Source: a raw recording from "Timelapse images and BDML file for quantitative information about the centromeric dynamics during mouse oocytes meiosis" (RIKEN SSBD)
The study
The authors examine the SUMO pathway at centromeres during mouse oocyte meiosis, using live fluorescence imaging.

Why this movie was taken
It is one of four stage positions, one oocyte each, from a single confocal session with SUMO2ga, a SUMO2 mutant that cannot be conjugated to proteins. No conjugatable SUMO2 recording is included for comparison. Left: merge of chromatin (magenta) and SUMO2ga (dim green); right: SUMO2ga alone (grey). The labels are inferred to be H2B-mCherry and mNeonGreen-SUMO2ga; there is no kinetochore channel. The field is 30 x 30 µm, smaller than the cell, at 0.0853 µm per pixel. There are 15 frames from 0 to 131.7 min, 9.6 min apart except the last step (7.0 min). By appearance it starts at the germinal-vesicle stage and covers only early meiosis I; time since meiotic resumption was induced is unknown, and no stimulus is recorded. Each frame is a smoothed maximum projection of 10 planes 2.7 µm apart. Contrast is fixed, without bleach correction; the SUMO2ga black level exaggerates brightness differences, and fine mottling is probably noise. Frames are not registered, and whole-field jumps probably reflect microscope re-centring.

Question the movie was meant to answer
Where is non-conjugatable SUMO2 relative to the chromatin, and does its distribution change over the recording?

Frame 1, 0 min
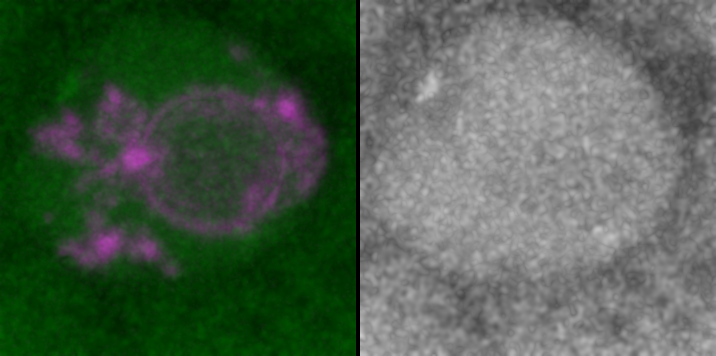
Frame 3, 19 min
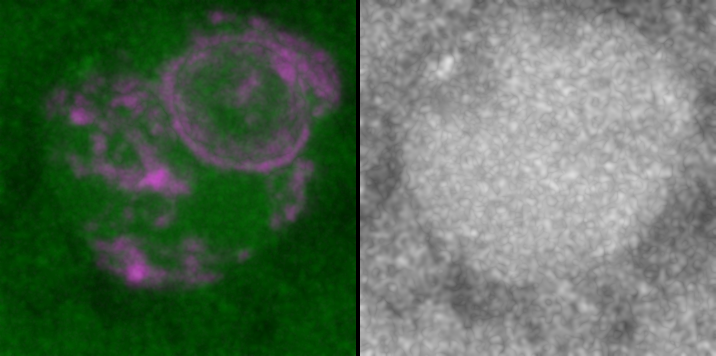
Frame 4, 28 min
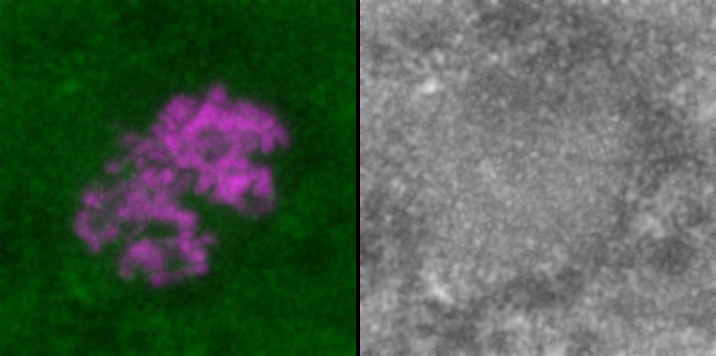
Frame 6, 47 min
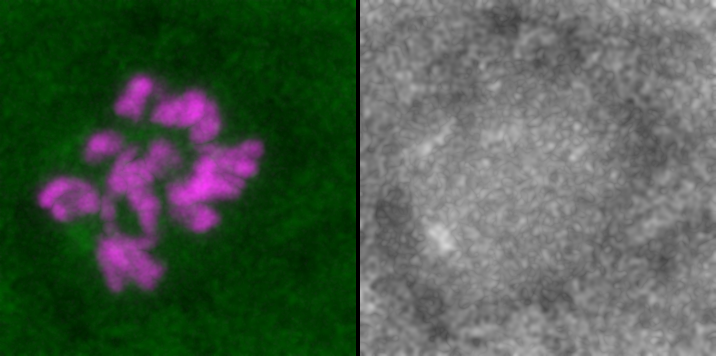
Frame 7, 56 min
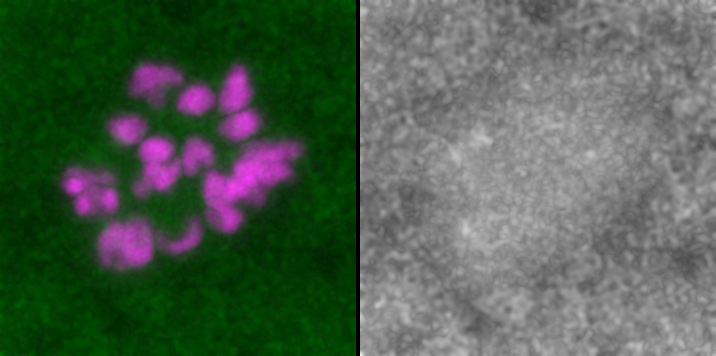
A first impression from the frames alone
Non-conjugatable SUMO2 foci behave like MTOCs: docked, stretched, approaching chromosomes, then fading. Seen: a focus at the nuclear edge at 0 min sits in a shallow indentation at 19 min, survives envelope breakdown, becomes a streak at 47 min, reaches in among the chromosomes at 56 min, and is not distinct at 66 min. The distance between it and a second focus falls from about 17 to 8 µm by 47 min. Known: mouse oocyte MTOCs dock in envelope invaginations, stretch, fragment and move toward chromosomes. Inference: SUMO2ga may concentrate non-covalently in MTOC material, for example through proteins with SUMO-interacting motifs. A probe aggregate or loss of focus remains possible. Lasting foci also challenge the reading of SUMO2ga as a purely diffusible control.

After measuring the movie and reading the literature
Unattachable SUMO2 forms spots beside oocyte chromosomes
In three of four mouse oocytes a SUMO2 protein that cannot be attached to other proteins forms faint spots at the edge of the nucleus that later lie beside the chromosomes, and in one oocyte the spot clearly stretches into a ribbon and splits, as spindle-organising centres do, although nothing imaged here proves what the spots are.

What decides this finding cannot be tested here: there is no MTOC marker, no microtubule channel and no inert fluorescent protein. What follows is what was seen, then inference.

Mouse oocytes build the spindle from acentriolar microtubule-organising centres (MTOCs). Around envelope breakdown these stretch into ribbons on the envelope, lie in invaginations and fragment. The first reader proposed that faint SUMO2ga spots behave like this.

The spots are real. In the main movie one is detected in 7 of 7 frames from 0 to 56 min and in none of the 8 later frames, at 1.23-1.35 times its surroundings. It sits at the nuclear rim, then in an indentation. A second spot is tracked only after breakdown; their separation falls from 17.2 to 7.7 µm while the chromosome group keeps its size. The 47-min streak, 4.2 µm long, is below the longest noise blob, 4.3 µm, so stretching is not established in this oocyte.

Across four oocytes, spots lie at the envelope before breakdown in three and beside the chromosomes afterwards in four, weakly in L1. Stretching exceeds all noise in L3 (8.3 µm) and marginally in L4 (4.5 µm). Splitting is seen only in L3, where a ribbon becomes an arc and then separate foci. Counting every detection without selection, there are 1.67 per frame around breakdown against about 0.6 before and after, and 31 of 40 lie near the chromatin edge against 17.3 expected. These detections are not independent, and the filter favours brightness edges.

Some results go against a simple story. The pair converges in L2 but pieces separate in L3. L4 and L1 show scattered single-frame spots, two in L4 at 4.7-5.9 µm from chromatin. Other detections near the L2 pair were left out of its distance. The projection spans 10 coarse planes, so contact with chromosomes and approach in depth are unproven, and fading could be defocus. Maximum projection skews noise positive, but it would not keep a spot in place for seven frames or draw a ribbon.

Inference: MTOCs or material around them, about 70%. Red bleed-through is excluded only off chromatin. Why the probe is there is open: non-covalent SUMO binding, perhaps through SENP3 reported near gamma-tubulin, or passive enrichment, since the probe also fills the chromosome area. The statement that SUMO2ga is not a diffusible control is therefore unproven.

The nearest paper opened, PMC4501430, gives the same shape sequence without SUMO. The source paper and one relevant SUMO paper could not be read. Next test: Cep192 with SUMO2ga, free mNeonGreen and an interaction-dead SUMO2ga.

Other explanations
1. Passive enrichment in organelle-poor material at MTOCs: foci are MTOCs but SUMO2 is irrelevant. For: the probe also fills the whole chromosome area after breakdown (in/out about 1.03-1.3). Against: foci are brighter than that area and ribbon-shaped in L3. About 30%; decisive test, free mNeonGreen, not available.
2. Probe aggregates carried along microtubules. For: tagged, probably overexpressed probe (inferred); in L2 a compact spot for most of its life; clear splitting in only 1 of 4. Against: L4 shows none until just before breakdown; L3 stretches and splits. About 15%.
3. Envelope folds, annulate lamellae or pore-protein remnants (RanBP2/RanGAP1/Ubc9; established knowledge). For: perinuclear onset, indentations. Against: foci in L2 and L4 lie outside the rim and persist after breakdown. About 10%.
4. Noise, filter or projection artefact for the main foci. The high-pass filter favours a brightness step such as the nuclear edge, which could inflate rim counts; against it, foci stand off the rim in L2 frames 4-5 and L4 frames 7-8. About 3%; single late detections may well be noise.
5. Bleed-through or two-colour autofluorescence. No red excess at off-chromatin foci. About 2%.

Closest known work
Nearest opened: PMC4501430, MTOCs marked by Cep192 stretch in envelope ribbons and invaginations, then fragment in mouse oocytes. Same shape sequence and timing; no SUMO. Left as new: an unconjugatable SUMO2 probe in structures that behave this way.
PMC4616058 (opened): SENP3 close to gamma-tubulin in mouse oocytes and needed for its placement; fixed cells, no unconjugatable SUMO.
PMC11496499 (opened): endogenous SUMO-2/3 nuclear, then on chromosomes; no MTOC signal in the passages read.
PMC9194678 (opened): SUMO and PML around oocyte chromosomes; different structures.
PMC9401080 (opened): unconjugatable SUMO2 in live cultured cells, not at lysosomes; centrosomes not found in the passages read.
PMC3322456 (not open): Wang 2010, SUMO pathway in mouse oocytes, directly relevant and unread. Yuan 2014 on SUMO-1 seen only as a reference.

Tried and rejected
A small-scale filter (sigma 2) separated foci poorly; sigma 3-4 with an area cut worked better. The threshold was set after seeing the foci. Inverted images are too lenient a null for a maximum projection, so random positions, focus-free frames and the unselected test were used. Contraction as cause of the approach: rejected for L2 frames 4-7 only. 'Foci converge' as a rule: rejected, since L3 pieces separate. 'Streak at 47 min' as established in L2: rejected (below the noise maximum). The last literature search was refused.

